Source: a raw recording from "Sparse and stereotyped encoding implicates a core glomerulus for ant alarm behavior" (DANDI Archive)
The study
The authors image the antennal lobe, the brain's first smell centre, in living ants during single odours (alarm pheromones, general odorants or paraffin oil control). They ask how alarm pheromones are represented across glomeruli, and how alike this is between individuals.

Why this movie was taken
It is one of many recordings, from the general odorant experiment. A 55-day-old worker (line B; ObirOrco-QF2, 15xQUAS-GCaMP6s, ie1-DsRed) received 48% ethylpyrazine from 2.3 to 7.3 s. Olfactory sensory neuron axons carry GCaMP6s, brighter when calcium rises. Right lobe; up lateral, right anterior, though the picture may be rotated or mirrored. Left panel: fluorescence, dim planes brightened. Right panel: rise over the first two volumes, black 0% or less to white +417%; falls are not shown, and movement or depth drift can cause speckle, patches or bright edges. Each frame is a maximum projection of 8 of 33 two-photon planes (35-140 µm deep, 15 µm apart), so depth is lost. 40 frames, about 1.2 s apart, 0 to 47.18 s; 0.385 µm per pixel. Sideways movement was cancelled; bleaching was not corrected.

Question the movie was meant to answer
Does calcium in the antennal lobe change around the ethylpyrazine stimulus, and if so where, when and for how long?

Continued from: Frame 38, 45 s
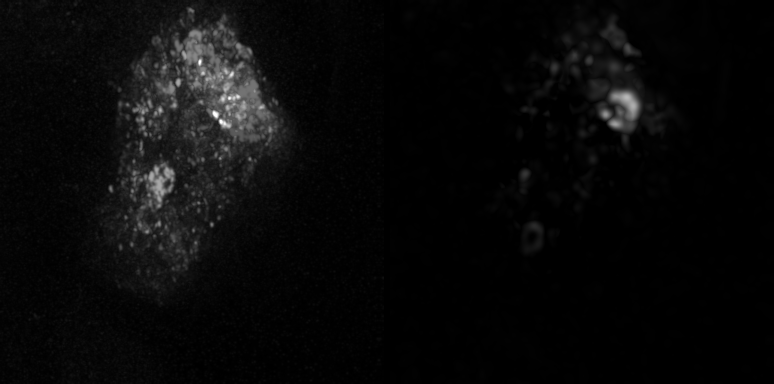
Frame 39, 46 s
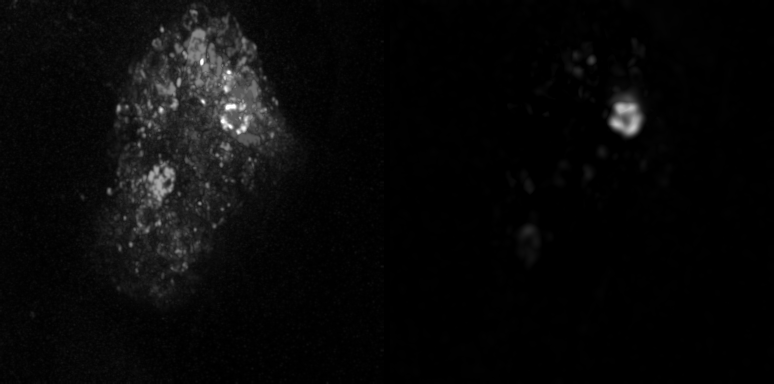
The ethylpyrazine-responsive glomerulus still holds high calcium in its sensory terminals about 39 s after the valve closed. The separate lobes seen at 45 s give way within one volume to a compact, closed, beaded rim with a dimmer core, and the same ring stands out again in the fluorescence. With no second odor pulse, this is probably the brain returning toward its earlier depth, so the breaks at 44-45 s were mostly movement rather than terminals falling silent.

The rim's brightest points reach roughly 300%, and the ring as a whole is about 30% weaker than on the plateau at 18-23 s, close to its level at 42 s. The rest of the lobe has dimmed by about 11% since the plateau, so bleaching or depth could account for part of the loss, and slow recovery for the remainder. Retained odor and slow calcium clearance remain the candidate causes of the long persistence.

Most weak patches fade and the far oval ring blurs, again following depth, while only a faint haze hugs the rim. The two weak areas in the middle of the lobe stay almost dark, as recovered glomeruli would. One glomerulus remains the only strong responder.

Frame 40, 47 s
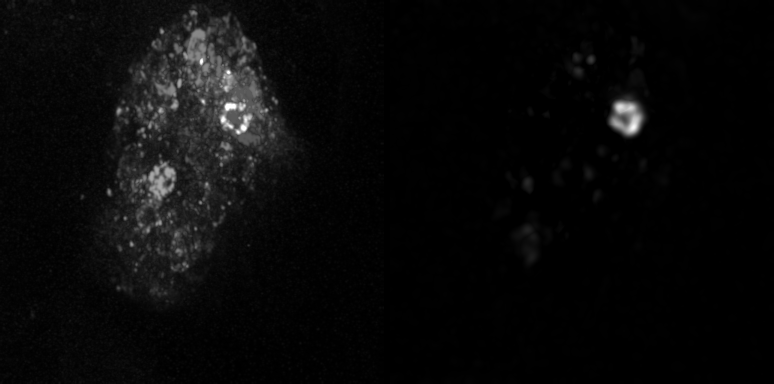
The ethylpyrazine-responsive glomerulus ends the recording with its sensory terminals still at high calcium, almost 40 s after the valve closed. Its closed, beaded rim brightens slightly from 46 s, with its strongest point again near the top of the map's scale. The compact cluster keeps its rounded form, but the broad smooth area is clearer in the fluorescence and the haze beside the rim thins, so a small depth change probably accounts for the gain better than renewed firing. Even so, the ring as a whole ends about a quarter below its plateau at 18-23 s, in a view much like that one. Bleaching or depth may explain about half of this; the rest suggests that recovery has begun slowly.

The far oval ring loses its outline and becomes an irregular patch, so it remains unconfirmed. The secure answer is one strong glomerulus, responding from about 5 s, reaching a plateau by about 11 s and staying raised for at least 42 s. Two weaker glomeruli in the middle of the lobe probably responded from about 7-8 s and had recovered by 34 s. Retained odor still driving the most sensitive receptors is the likelier cause of the persistence, though slow calcium clearance is not excluded. Full recovery lies beyond this recording.

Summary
Olfactory sensory neurons carry odor signals from the antenna to the antennal lobe, where GCaMP6s reports calcium in their axon terminals. The terminals are at rest at 0 s and still unchanged at 4 s. Ethylpyrazine flows from 2.3 to 7.3 s. One glomerulus begins to respond at about 5 s, is strong by 6 s, keeps rising after the valve closes and levels off by about 11 s, with its brightest points at the top of the map's scale. Its active terminals form a beaded ring around a dimmer core. The plateau holds to about 23 s. Several other areas brighten much more weakly; two in the middle of the lobe rise from about 7-8 s, hold at about 50% and 75% to 23 s, and are below 20% by 34 s in a similar view.

From 24 s the ring repeatedly breaks up and re-forms within one or two volumes while the rest of the lobe changes layout. Movement in depth explains this better than neurons switching off and on. The ring is closed and strong again at 30, 41 and 47 s, but in similar views it ends about a quarter below its plateau. Dimming of the whole lobe, by bleaching or depth, may explain about half of that. These receptor neurons are probably still firing to retained odor, with recovery only beginning.

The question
The movie answers it largely. Calcium rises strongly in one glomerulus, beside or overlapping the broad smooth area. The ring is absent at 0-4 s, faint at 5 s and obvious at 6 s; the plateau at 11-23 s and closed rings at 30, 41 and 47 s show it lasting at least 42 s. Its full duration is unknown because the recording ends first.

The two mid-lobe glomeruli are probable weak, shorter responders: a second ethylpyrazine trial in the same ant shows one strong glomerulus with two weak ones at matching positions relative to it. The far oval ring and the outer crescent remain unconfirmed. Decreases are not displayed. Airflow alone is an unlikely cause: a related study from this group describes an olfactometer that redirects stimulus air rather than adding it (PMC11265976), and 3-hexanone in this ant drives a different, broader set of glomeruli. A paraffin oil trial was not available to compare here.

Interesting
1. The strong response outlasts the odor by almost 40 s. Ethylpyrazine may linger around or inside the antennal hairs, or the terminals may clear calcium slowly. Prolonged responses in sensory axons also occur in flies (PMC5960692). In this ant's 3-hexanone trial most glomeruli lose most of their calcium by about 25 s, and the glomerulus in the place of the strong ethylpyrazine responder loses most of its by the end, so a general failure of clearance is unlikely and retained ethylpyrazine is favored. I am confident of the persistence, moderately of its cause. Recording from the hairs while measuring odor at the antenna with a photoionization detector would test it.

2. The active terminals form a shell around a dimmer core. Sensory axons may synapse mainly in the rim; in honeybees their branches lie mainly in the outer region of each glomerulus (PMC4148592). I am moderately sure, because the ring recurs, but projection blurs its depth. Finely spaced stacks with synaptic and projection neuron labels would test it.

3. One glomerulus greatly outweighs all others at this high concentration (48%), and it stays active after the weak ones fade. A receptor especially sensitive to ethylpyrazine would do both, still responding to traces too dilute for the others. Confidence is moderate, since movement and the 15 µm spacing could distort weak responses, and two other ants each show two strong glomeruli. A dilution series with related pyrazines, a calcium-insensitive marker for motion correction, and more ants would test this.

